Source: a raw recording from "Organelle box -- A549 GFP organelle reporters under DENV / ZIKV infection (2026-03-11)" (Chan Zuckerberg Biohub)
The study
Live A549 human lung adenocarcinoma cells, each well carrying one GFP-tagged organelle marker, were imaged in 3D every 6 h on a spinning-disk confocal, either uninfected (two replicate wells) or infected with Dengue or Zika virus. With this marker there are 9 Dengue fields (well C4), 9 Zika fields (D4) and 17 uninfected fields (A4, B4).

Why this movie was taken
It is one field of the Dengue well C4, part of a systematic collection and not chosen for what it shows. Left panel: GFP-tagged RPL36, a marker for ribosomes, as a maximum projection that may not span the cells' whole depth, shown with gamma 0.7; the brightest parts can saturate. Right panel: label-free phase of the same field, one plane. Scale 0.353 µm per pixel (each panel about 210 µm wide). Only 4 frames, at 0, 6, 12 and 18 h after the first frame; filming began a few hours after virus was added, dose not given. No channel reports which cells are infected. Cells can move, divide or detach unseen between frames. No correction for bleaching, drift or focus was added. Fields of one well may overlap and are not independent replicates.

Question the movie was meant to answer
In a well given Dengue virus, do the distribution or brightness of the ribosome marker, or the cells' shape and number, change over 18 h, and does any change differ from uninfected or Zika wells?

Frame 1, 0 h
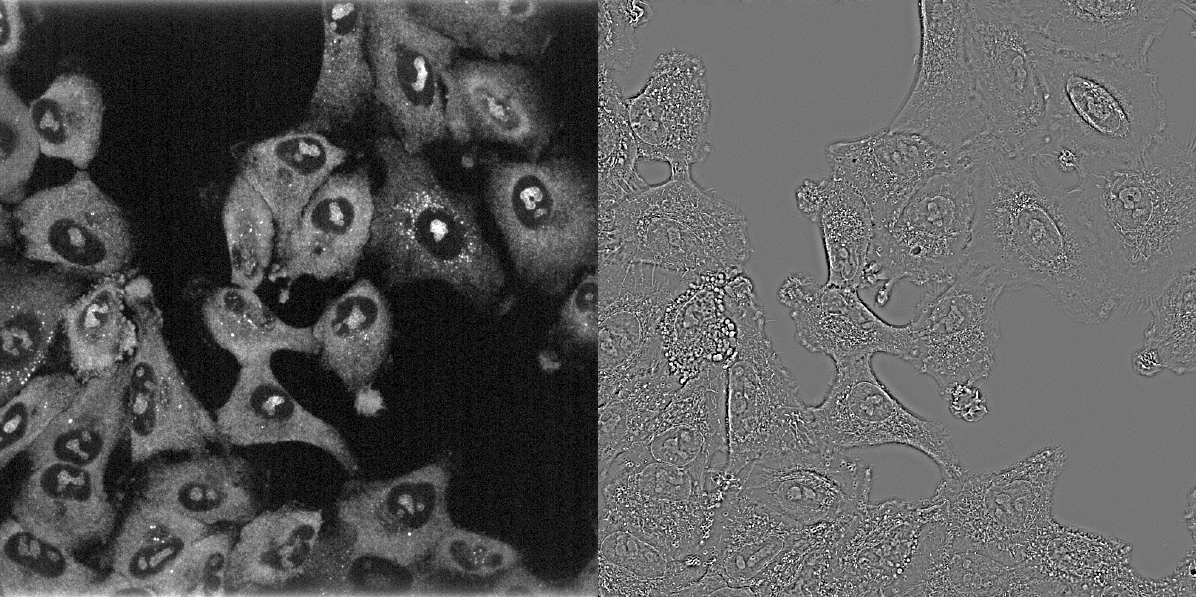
These A549 lung epithelial cells are making and using ribosomes, and RPL36-GFP shows both ends of that pathway. RPL36 is a large-subunit protein: it is made in the cytoplasm, imported into the nucleus, built into pre-60S particles in the nucleolus, and exported to join translating ribosomes. Accordingly, the marker fills the cytoplasm and concentrates in one or a few lobed nucleoli per nucleus, while the nucleoplasm between stays dark, probably because subunits cross it quickly.

Dengue virus has a positive-strand RNA genome that host ribosomes translate at the ER; in other work, infection remodels perinuclear ER and represses host translation, A549 cells included (PMC5225315). The experiment asks whether ribosome distribution or cell survival shifts as a result. Infection in individual cells is not reported here.

A few hours after virus addition, most cells are flat, spread and joined in a subconfluent sheet with well-formed nucleoli, so there is no field-wide cytopathic effect. One cell near the left edge is granular and blebbed but keeps its nuclear outline and a bright nucleolus, so it may be dying or only stressed or re-spreading. Small blebbed bodies cling to a few neighbours, as they do in uninfected wells. Some cells carry bright perinuclear puncta, densest in one large cell; these could be lysosomes degrading tagged protein, aggregates or autofluorescence. Uninfected cells have such puncta too, so none of this points to Dengue.

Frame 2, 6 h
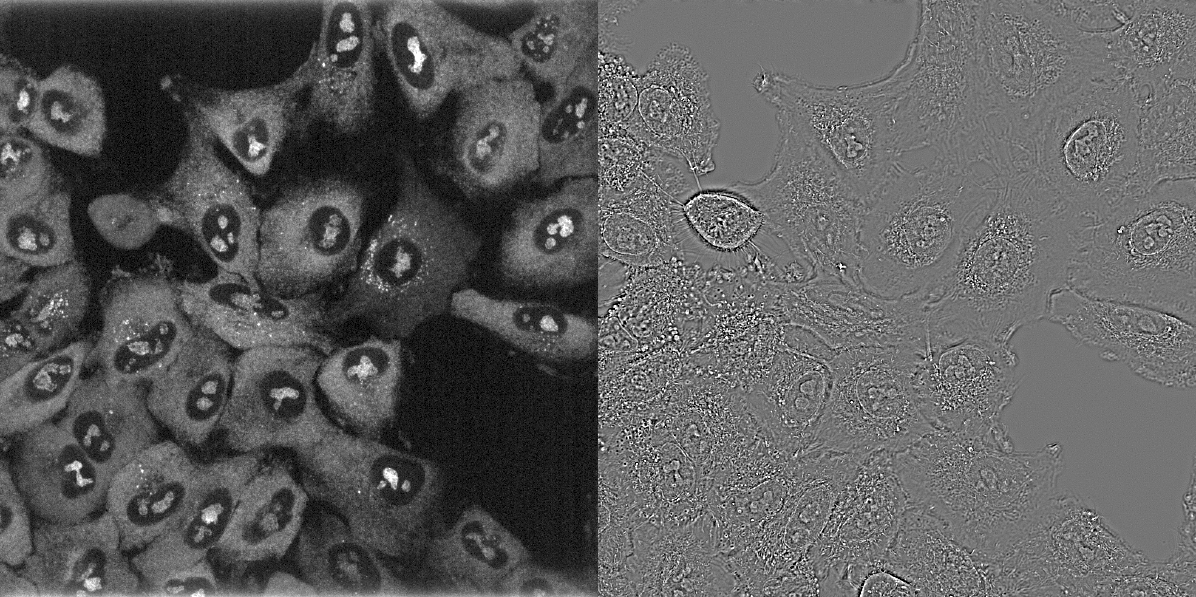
The cells are still growing and moving six hours on, and most still appear to be making ribosomes: RPL36 remains concentrated in lobed nucleoli and spread through the cytoplasm, with no consistent field-wide redistribution. They have spread and rearranged to close most of the central gaps. The nuclei in view rise only slightly, from about 33 to the high thirties, so spreading of existing cells accounts for most of the closure.

One cell at the left edge of the central group has rounded up, attached by fine retraction fibres. It has lost its nuclear outline and nucleoli, and its RPL36 is diffuse around a slightly darker central patch. This is probably mitosis: envelope breakdown and nucleolar disassembly let ribosomes surround the chromosomes, which exclude them. Its smooth outline argues against blebbing death. A second smooth, rounded cell with even RPL36 is cut by the edge of the field and may also be dividing.

What appears to be the puncta-rich cell still has its puncta and a prominent nucleolus, so the puncta do not mark imminent death. The blebbed cell is no longer identifiable; whether it detached or recovered is unknown. Nothing here yet points to Dengue damage, though infection could be progressing silently.

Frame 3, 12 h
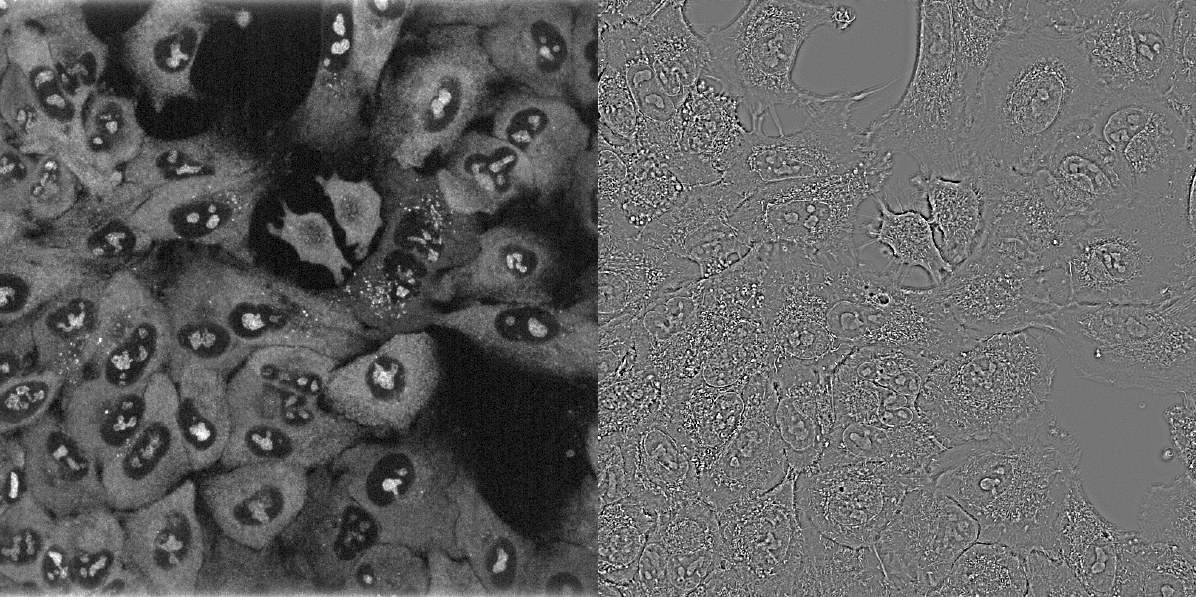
The cell population is still dividing and spreading. In the centre, two small, similar-sized cells sit side by side in a new clearing, their ragged edges drawn into short processes. Both have lost nucleolar RPL36 and keep only a mottled, slightly darker central patch. They are probably newly separated daughters re-spreading after mitosis, with nuclei still small under ribosome-filled cytoplasm and nucleoli not yet rebuilt. Their matched state makes infection-driven retraction less likely but does not exclude it. They lie where a flat interphase cell sat at 6 h, its likely mother; the earlier rounded cell cannot be traced.

What is probably the puncta-rich cell now shows two lobed nuclei with puncta around both, so it may have divided and shared them, though overlapping neighbours could look similar.

Neighbours have closed much of the upper-left gap and narrowed the lower-right one. Beside the upper-left gap two cells have become coarsely granular, yet both keep their nuclei and nucleoli, so they may be stressed but are not clearly dying. Nearly all other cells keep bright nucleoli and diffuse cytoplasmic RPL36, so ribosome distribution gives no clear sign of Dengue damage.

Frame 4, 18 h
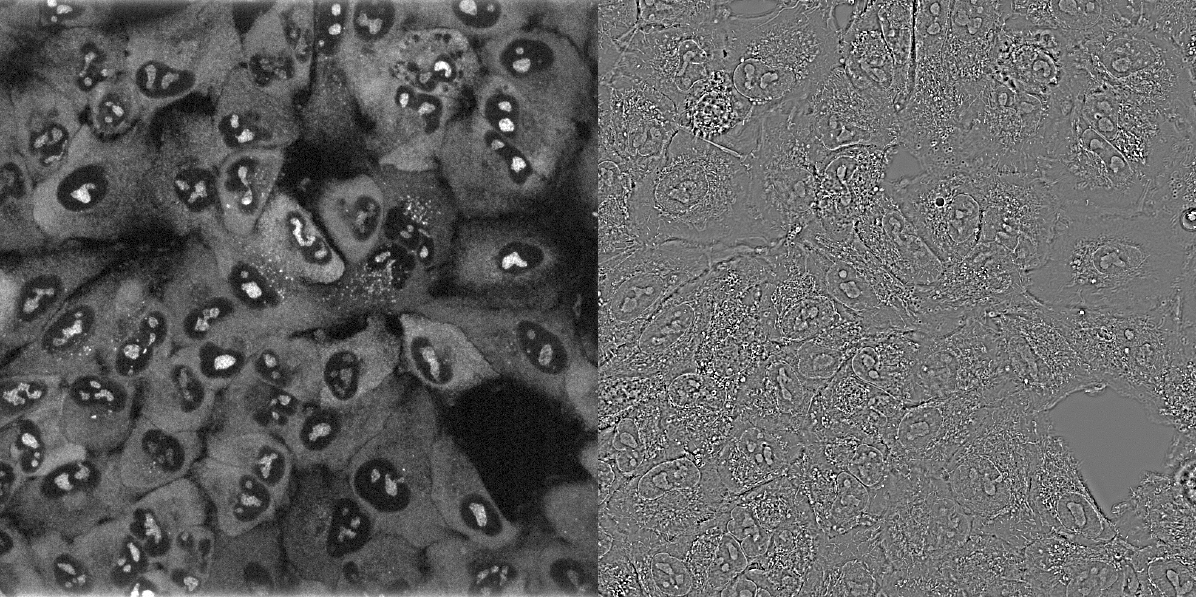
The population keeps growing and sealing its sheet, and its ribosome production looks intact. Two cells with nuclei now fill the central clearing, probably the 12 h daughters. One has a bright, lobed nucleolus in a dark nucleoplasm; the other's nucleolus is about half as bright. If these are the daughters, import and nucleolar assembly have resumed, supporting mitotic exit over infection-driven retraction.

Cells have closed most of the upper gap and narrowed the lower-right one. The puncta-rich cell still has two lobed nuclear clusters with no clear border between them, so a binucleate or multilobed cell now seems as likely as the division I suggested; such cells also occur in an uninfected well.

One cell at upper right has dark, RPL36-excluding vacuoles about 2 to 4 µm wide around its nucleus yet keeps a bright nucleolus. These could be swollen endosomes or ER, or lipid droplets. At this time, larger foam-like vacuoles fill a few cells in another Dengue field and in two Zika fields, but in neither of two uninfected fields, so a virus effect is plausible though unproven. A granular cell at upper left looks more compact, perhaps dying. Elsewhere RPL36 shows no consistent redistribution, and its slight overall dimming matches the uninfected fields.

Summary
RPL36 is made in the cytoplasm, imported into the nucleus, assembled into large subunits in the nucleolus and exported for translation. The marker therefore fills the cytoplasm and the nucleoli, leaving the nucleoplasm dark. At 0 h the A549 cells formed a broken sheet with lobed nucleoli and one granular, blebbed cell that still had a nucleus and nucleolus. By 6 h cells had spread into the central gaps, and one had rounded up without nucleoli, probably in mitosis; a second rounded cell lay at the field edge. At 12 h two matched cells lacking nucleoli sat in a central clearing, probably new daughters. At 18 h two cells there had nuclei and nucleolar RPL36, one nucleolus still dim, consistent with nucleolar rebuilding after division. Visible nuclei rose from about 33 to about 60 through division, migration or both, and covered area rose from about two-thirds to about 95%. Nearly all cells kept the same ribosome pattern. Two cells were granular at 12 h; at 18 h one cell had vacuoles and another looked granular and compact.

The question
The movie answers this partly. Cell number and spreading clearly increased from 0 to 18 h, without widespread rounding or loss. RPL36 distribution stayed stable: nucleolar and cytoplasmic pools persisted in nearly all cells in every frame. The main exceptions were the probable mitotic cells at 6 and 12 h and the vacuolated cell at 18 h. Two uninfected fields behaved much alike: coverage rose from 69 to 95% and from 53 to 84%. Cytoplasmic RPL36 dimmed about 9% here, against 6 and 10% there and about 12% in two Zika fields, and the nucleolus-to-cytoplasm ratio rose slightly everywhere; spreading, bleaching or focus could explain both. The one visible difference is vacuolation: a few cells had vacuoles at 18 h in both Dengue fields and both Zika fields examined, but in neither uninfected field. With so few fields, one Dengue well and one Zika well, and no infection marker, this is a lead, not a proven virus effect. The stable ribosome pattern could mean few infections, late infection or little effect on this marker; Dengue can repress translation initiation in A549 cells (PMC5225315), which need not move ribosomes visibly.

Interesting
1. At 18 h one upper-right cell has vacuoles about 2 to 4 µm wide that exclude ribosomes, yet its nucleolus stays bright. Larger, foam-like vacuoles fill cells in another Dengue field and two Zika fields, not in two uninfected ones. They could be swollen ER or endosomes, or lipid droplets. In Zika-infected human myoblasts, vacuolation resembles paraptosis, a death with swollen ER (PMC7508361). The vacuoles are clear; a link to infection is low to moderate in confidence. Test by staining for viral NS3 or dsRNA, with ER, endosome and lipid markers, and counting such cells across all fields.

2. The puncta-rich cell, probably the same one throughout, appears to go from one nucleus at 0 and 6 h to two or a multilobed group at 12 and 18 h. Failed cytokinesis is possible, as is overlap. A binucleate cell and puncta-bearing cells also occur in an uninfected field, so neither feature needs virus. Confidence is low to moderate. Test with frequent imaging, membrane and DNA labels, and LAMP1 to ask whether the puncta are lysosomes.

3. The two probable sisters differ at 18 h: one nucleolus is about twice as bright as the other. They may rebuild ribosome production at different rates, though focal depth or mistaken identity could explain it. Confidence is low. Test by tracking sisters every few minutes with fibrillarin and nascent-rRNA labelling.

